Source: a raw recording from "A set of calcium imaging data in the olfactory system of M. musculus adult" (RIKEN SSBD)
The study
In vivo two-photon GCaMP imaging at several stages of the mouse olfactory system, comparing activity during nasal airflow (natural breathing, artificial sniffing or continuous flow) and during odors at several dilutions.

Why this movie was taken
It is one trial of a concentration series with guaiacol, acetophenone and blank trials, not selected for what it shows. A living, tracheotomized adult mouse receives artificial sniffing, one cycle per 0.6 s (inferred). The olfactory bulb is imaged; the signal is GCaMP3 in mitral/tufted cells, probably their dendrites in glomeruli (inferred). The odor is guaiacol 1:8100 (inferred from the file label). Stimulus times are not recorded; odor onset is inferred at about 55 s, offset unknown. Both panels show the same 493 x 24 µm strip (0.66 µm per pixel, enlarged 3x). Top: gray fluorescence, lightly smoothed. Bottom: dF/F against the mean of 48-53 s, 4 µm blur: black no change, red +30%, yellow +80%, white +150% or more, blue -25%, cyan -50%. There are 208 frames, 0.105 s apart, each the mean of 3 scans, from 48.0 to 69.8 s of a 73 s recording. No motion or bleaching correction; detector offset not subtracted. No labels mark individual glomeruli.

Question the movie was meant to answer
Does fluorescence along the strip change with sniff cycles or around the inferred odor time, and if so where, when and in which direction?

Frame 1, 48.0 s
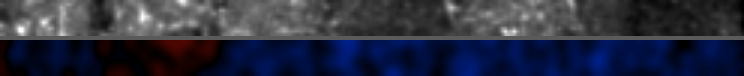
The strip crosses the olfactory bulb's input layer, where each glomerulus gathers axons from sensory neurons that share one odorant receptor and relays their drive to mitral and tufted cell dendrites. In other work, glutamate from those axons depolarizes the dendrites, calcium enters and GCaMP3 brightens, while periglomerular and other interneurons inhibit the same cells. Airflow alone can also drive this pathway, because many sensory neurons respond to mechanical pressure as well as odor. Artificial sniffing, uncoupled from the animal's own breathing by the tracheotomy, therefore lets the experiment ask how dilute guaiacol alters activity already paced by airflow.

At this moment, about 7 s before the inferred odor onset, the dendrites are at rest or under airflow drive only. GCaMP3 outlines several textured domains, some about 80 µm wide with dim gaps between them, the size expected of glomeruli, though none is identified. One domain sits slightly above its 48–53 s mean, while most of the others lie slightly below theirs. Neighboring glomeruli may be at different phases of the sniff cycle, but noise or small tissue movement could produce such weak differences. A single frame cannot separate these; repetition at about 0.6 s would favor airflow.

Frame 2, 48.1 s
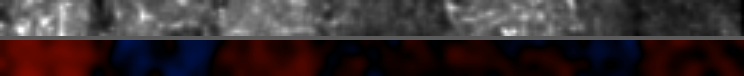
The strip's dendritic calcium signals shift in opposite directions within about 0.1 s, well before the inferred odor, so guaiacol is not needed to explain it. GCaMP3 in the domain at one end goes from slightly below its mean to about 12% above it, and the third domain also rises, from about 6% below to 6% above. The second domain, the only one raised before, falls to about 3% below its mean, while the rest of the strip changes weakly and unevenly.

The borders of these changes roughly match the dim gaps between domains, as expected if each glomerulus follows its own receptor's input at its own sniff phase. The rises could be calcium entering under airflow drive. The second domain's small drop could be calcium clearing: GCaMP3 decayed in about 0.2 s in beating heart cells (PMC4630588), so a change of about 6% of total brightness in 0.1 s is within its reach if part of the resting signal depends on calcium. Noise or a slight focus shift may contribute, although the bright spots stay in place laterally. One reversal does not establish a sniff rhythm.

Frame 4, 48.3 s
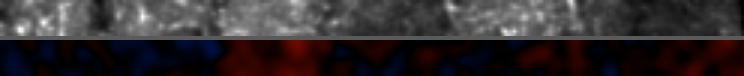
Calcium signals in the dendrites part ways by domain, still about 7 s before the inferred odor. GCaMP3 in the third domain climbs to about 12% above its mean at 48.2 s and is still about 6% above at 48.3 s. The first holds its rise for about 0.1 s, then falls to around its mean in the next 0.1 s. The domains beyond the third brighten together only briefly, at 48.2 s, and have largely faded to a weak patchwork by 48.3 s.

The third domain reaches its highest point about one frame after the first, which fits airflow drive arriving a little later, or calcium lingering longer, in that glomerulus. The shared rise fits one breath of air reaching many receptors at once. The first domain's fall of about 12% of total brightness in 0.1 s is steep for GCaMP3 unless much of its resting signal depends on calcium; a focus change in depth or noise could add to it, though nothing shifts sideways. The second domain remains slightly below its mean, so its earlier drop was not a single-frame fluctuation, though inhibition is not shown. This interval is shorter than one sniff, so rhythm remains untested.

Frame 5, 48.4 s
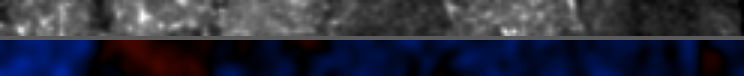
The second domain's dendrites probably take in calcium now, while signals across most of the strip fall, still well before the inferred odor. GCaMP3 there goes from about 2% below its mean to about 4% above it within 0.1 s, a small rise. The first domain drops to about 10% below its mean, the third loses its rise, and most domains beyond it turn slightly negative.

Airflow-driven input reaching the second glomerulus later than its neighbors would explain this opposition. The domain was also raised at 48.0 s, so it may be entering the same sniff phase again, but one return after about 0.4 s does not establish a 0.6 s cycle.

The wide fall has now run for two frames, about 0.2 s from the first domain's peak, close to the 0.2 s decay reported for GCaMP3 in other cells (PMC4630588). Calcium clearing together after a shared pulse of airflow could therefore account for it, without inhibition. A uniform brightness loss cannot explain the second domain's rise, and the bright spots stay in place, although a change in focal depth is not excluded.

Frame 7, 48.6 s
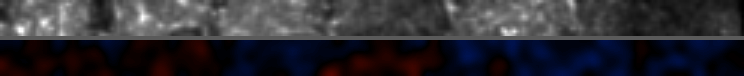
The second domain's dendrites keep a small calcium rise for about 0.2 s, while much of the strip dips further and then partly recovers, still well before the inferred odor. At 48.5 s GCaMP3 in the first domain falls to about 15% below its mean and most domains beyond the second also darken, while the second peaks about 5% up. By 48.6 s the second has faded to about 2% above, the first is near its mean, the fourth is weakly raised in patches, and the third and fifth remain slightly below.

The second domain's opposition across its neighbors' whole swing makes single-frame noise less likely and fits airflow-driven calcium entry in that glomerulus at its own phase. The first domain's recovery within 0.1 s fits new calcium entry, and the simultaneous lift elsewhere is expected if the next inhalation reaches many glomeruli together; a small change of focal depth could look similar.

About one sniff cycle has now passed since 48.0 s, and the second domain is again slightly raised; that agrees with a 0.6 s rhythm, but more cycles are needed.

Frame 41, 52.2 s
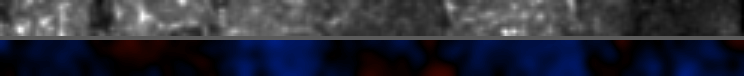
The mitral/tufted dendrites are probably following the artificial sniff, with each glomerulus at its own phase, still about 3 s before the inferred odor. Since 48.0 s their signals have cycled every 0.60 s. In the latest cycle GCaMP3 in the first domain rises to about 10% above its mean at 51.7–51.8 s and falls to about 15% below at 52.1 s. The third to fifth domains follow it closely, lagging by roughly 0.02–0.05 s on average over these cycles. As they all fall, the second rises to about 6% and holds at 52.0–52.1 s, close to half a cycle out of step.

The same order appeared near 48.1–48.6 s, six sniffs earlier. Receptor-specific airflow sensitivity would explain the staggered timing; in other work tufted cells lock to a common sniff phase while mitral cells' calcium peaks are spread more widely (PMC7378796). The second glomerulus could receive later input or be inhibited while its neighbors are active. The swings take about 0.3 s each way, which is compatible with GCaMP3, and the bright spots stay in place sideways, although focus changes in depth locked to sniffing are not excluded.

The far domain, beyond the fifth, carries a weak version of the same rhythm, about 4% each way. At the matching phase the second domain is again slightly raised, while the third is modestly lower than at 48.6 s; no sustained response is evident.

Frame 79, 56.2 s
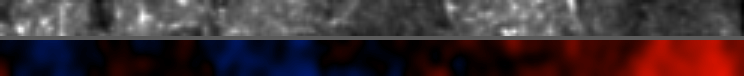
The dim glomerulus-sized domain beyond the fifth, at the far end of the strip, is probably responding to guaiacol, within about 0.5 s of the inferred odor onset. Its GCaMP3 signal cycled weakly around its mean before. It first exceeds that range at about 55.5 s, reaching 14%, then keeps about 4% above its mean in the trough, climbs to roughly 30–35% at 56.0–56.1 s and is still about 22% up at 56.2 s. Receptors matched to guaiacol would add drive at each sniff, and calcium might not fully clear before the next. In this strip's blank trial the far domain shows no comparable sustained rise, while guaiacol at 1:2700 raises it at the same time, which supports odor as the cause.

The fifth domain and the narrow zone between it and the far domain also sit higher than at the matching sniff phase; some of that may be spread light from their responding neighbor. The first domain still swings from about -17% to +15% while the second moves oppositely, so the airflow-like rhythm continues, and the third shows no clear odor rise.

The far domain's sharp border argues against a uniform focus shift, and its fall after the peak is no faster than GCaMP3 can follow. The dim baseline makes the percentage look large, but the added brightness is real, as the domain visibly lightens in the fluorescence itself.

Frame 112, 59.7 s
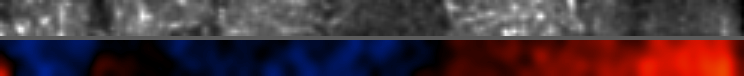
Guaiacol is probably still driving the far glomerulus-sized domain about 4–5 s after the inferred onset, on top of the sniff rhythm. Its GCaMP3 signal has peaked once per sniff since 56.1 s, highest at about 48% near 58.5 s. In the latest cycle it falls from about 41% above its mean at 59.1 s to 14% at 59.4 s, then returns to about 30%. The trough is higher than the 4% seen early in the response, as expected if calcium persists between sniffs. This repetition makes a one-off movement unlikely. The narrow zone between the fifth and far domains is also raised, to about 16–18% at peaks.

The first domain's peaks shrink sniff by sniff, from about 11% above its mean at 56.5 s to just below it at 59.6 s, and its trough deepens to about -22%. The third and fourth also peak only near their means, whereas the fifth still peaks about 10% above. Guaiacol at 1:2700 lowers the first domain in the same way, while in the blank trial it rises instead, so bleaching or steady drift is a poor explanation. Lateral inhibition from the responding glomerulus is one possibility, but in other work suppressed mitral/tufted calcium nearly always came with reduced glutamate input (PMC8059884), so weakened sensory drive is at least as likely. The second still opposes its neighbors weakly.

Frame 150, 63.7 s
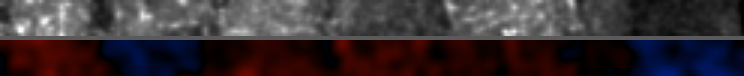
The far domain's guaiacol response ends in this interval, after one last strong burst, probably because the odor was shut off. Its peaks first sag to about 24% at 60.3 s. Then at 61.4–61.5 s its GCaMP3 signal jumps to about 55% above its mean, and the first domain, held at or below its mean for several sniffs, leaps to nearly 30% above, its highest in the movie so far. The far domain's next peaks are about 41% at 62.0 s and 16% at 62.6 s, and it is back at its mean by 63.0 s, so the response fades over about 1.5 s, or two to three sniffs.

The same paired burst appears at the same time with guaiacol at 1:2700, and in acetophenone trials strongly driven domains begin to fall at about 61.4 s, so a switch in the air stream near then is likely, though offset was not recorded. The first domain's burst could be release from suppression or extra drive during the switch; glomeruli that respond to odor offset are known but uncommon (PMC3578271). Residual odor washing out over two sniffs would explain the stepwise decline better than adaptation, since the largest peak comes just before it.

From 63.1 s the far domain sits about 2–6% below its mean. The other domains have regained their airflow-like rhythm: the first peaks about 9% above its mean and falls to about -16%, the third to fifth peak about 8–13% above, and the second rises weakly as its neighbors fall. This recovery weakens bleaching or steady drift as the cause of their earlier reduction and fits a reversible loss of drive, or reversible inhibition, during guaiacol.

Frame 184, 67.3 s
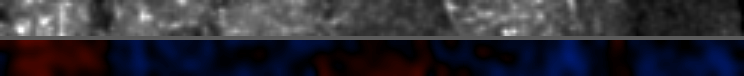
The mitral/tufted dendrites are in their airflow-like rhythm, and guaiacol no longer visibly drives the far glomerulus-sized domain. In the first domain GCaMP3 rises to about 11% above its mean at 66.7 s, falls to around -14% at 67.0 s and is rising again at 67.3 s, one sniff later. The third to fifth domains follow the first by roughly 0.02–0.04 s on average, much as before the odor, while the second still moves oppositely and peaks about 3% up in this last cycle.

The far domain has also returned to a weak sniff rhythm, but around a lower level. It cycles each 0.6 s between about 2–3% below its mean and 8–10% below, a swing somewhat smaller than before the odor. Its receptor-specific airflow drive therefore seems to persist, about in step with its neighbors, on a slightly reduced baseline. Adapted sensory input, reduced tonic drive or prolonged inhibition could sustain that reduction about 4 s after the response ended. Local bleaching or focus drift remains possible, because the drop is small and the other domains also sit slightly lower than at the start; the domain's dim baseline makes a small loss look larger as a percentage.

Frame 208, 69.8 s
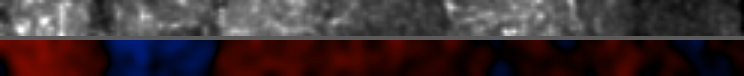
The mitral/tufted dendrites are still following the artificial sniff, and the guaiacol-responsive far domain shares the rhythm from a slightly lowered level. GCaMP3 in the first domain falls from about 12% above its mean at 69.2 s to about 12% below at 69.5 s, then regains its peak by 69.8 s, one sniff later. The third and fourth rise with it, while the second again opposes them, peaking only about 3% up near 69.5 s.

The far domain dips to about 9% below its mean at 69.5 s and comes close to its mean in the last two frames. Most of that return is its own sniff peak, since it also came within about 2% of its mean near 68.6 s. The last peak is only slightly higher, so waning inhibition or recovering tonic input is possible but not shown, and two frames could still be noise. In the blank trial the far domain ends about 1% below its start, so most of the roughly 6% average lowering here is not the ordinary drift of a trial; guaiacol at 1:2700 leaves only about 2%, so it is not a dependable after-effect of the odor either.

Together the notes support a 0.6 s sniff-locked rhythm throughout and one localized, reversible rise around the inferred odor. The lack of sideways movement, and the loss of the first domain's rhythm during acetophenone in other trials while its neighbors kept theirs, favor neural activity over tissue movement.

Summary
Sensory neurons sharing one odorant receptor converge on a glomerulus and excite mitral/tufted dendrites, where calcium entry brightens GCaMP3. Other work shows that airflow also drives this pathway and that interneurons inhibit it. Here the glomerulus-sized domains fluctuated throughout with a cycle of 0.60 s. Before the inferred odor the first swung from about -15% to +15%, the third to fifth lagged it by roughly 0.02–0.05 s, and the second moved about half a cycle out of step at about ±5%. The far domain carried a weaker rhythm of about ±4%.

The far domain rose to about 14% at 55.5 s and to over 30% at 56.1 s. It then peaked about twelve times, once per sniff, until 62.6 s, as expected if each sniff renewed guaiacol drive before calcium cleared. Its peaks reached about 48% near 58.5 s and sagged to 24% by 60.3 s. At 61.4–61.5 s the far domain jumped to about 55% and the first domain to nearly 30%. The far signal then faded over about 1.5 s, to its mean by 63.0 s. From about 57 to 61 s the first domain averaged 9% below its earlier level, and the third and fourth were lowered less; all recovered.

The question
Largely answered. Fluorescence changes with each sniff in every domain, in both directions, with the second opposing the rest; 51.7–52.2 s and 69.2–69.8 s show this well. Around the inferred odor, the clear lasting change is an increase in the far domain from about 55.5 to 62.6 s, with a smaller increase in the zone beside it and a decrease in the first, third and fourth domains. Afterwards the far domain cycles about 6% lower on average. The kymograph and the 56.2, 59.7 and 63.7 s frames show the odor-period change best. The blank trial of this strip has no sustained far rise, and guaiacol at 1:2700 repeats it with the same timing, so guaiacol is the likely cause. The blank is not silent, however: its first domain rises by up to about 50% from 55.8 s, perhaps from residual odor or switching of the air stream. Sniff and odor times are unrecorded. No sideways tissue movement follows the sniff, and acetophenone abolishes the first domain's rhythm while its neighbors keep theirs, so most of the swing is probably neural; movement in depth is not fully excluded.

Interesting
The second domain opposes its neighbors in this trial, and does so before odor in all five trials compared, including the blank. It keeps cycling late in an acetophenone 1:8100 trial, when the first domain has fallen silent, so inhibition driven by that one neighbor is unlikely to be the whole cause. Its glomerulus may receive later airflow input or be inhibited by others. I am confident of the opposition but unsure of the cause; recorded sniff pressure and local inhibitory blockers would help.

The burst at 61.4–61.5 s, shared by the first and far domains, recurs with guaiacol at 1:2700. Domains driven by acetophenone begin to fall at about the same time, so it probably marks the switch away from odor. It could be release from suppression, or a brief surge of odor or flow. I am confident of the timing but unsure of the mechanism; odor and flow monitoring would separate these.

The first domain's lowered signal during guaiacol is repeated at 1:2700 and opposite to the blank. It could reflect interglomerular inhibition, but strong lateral inhibition is scarce in this circuit (PMC6367436) and suppressed mitral/tufted calcium usually accompanies reduced glutamate input (PMC8059884). Imaging the sensory axons or glutamate would test this. The far domain's later undershoot is small and weaker in the other guaiacol trial, so I have low confidence in it.

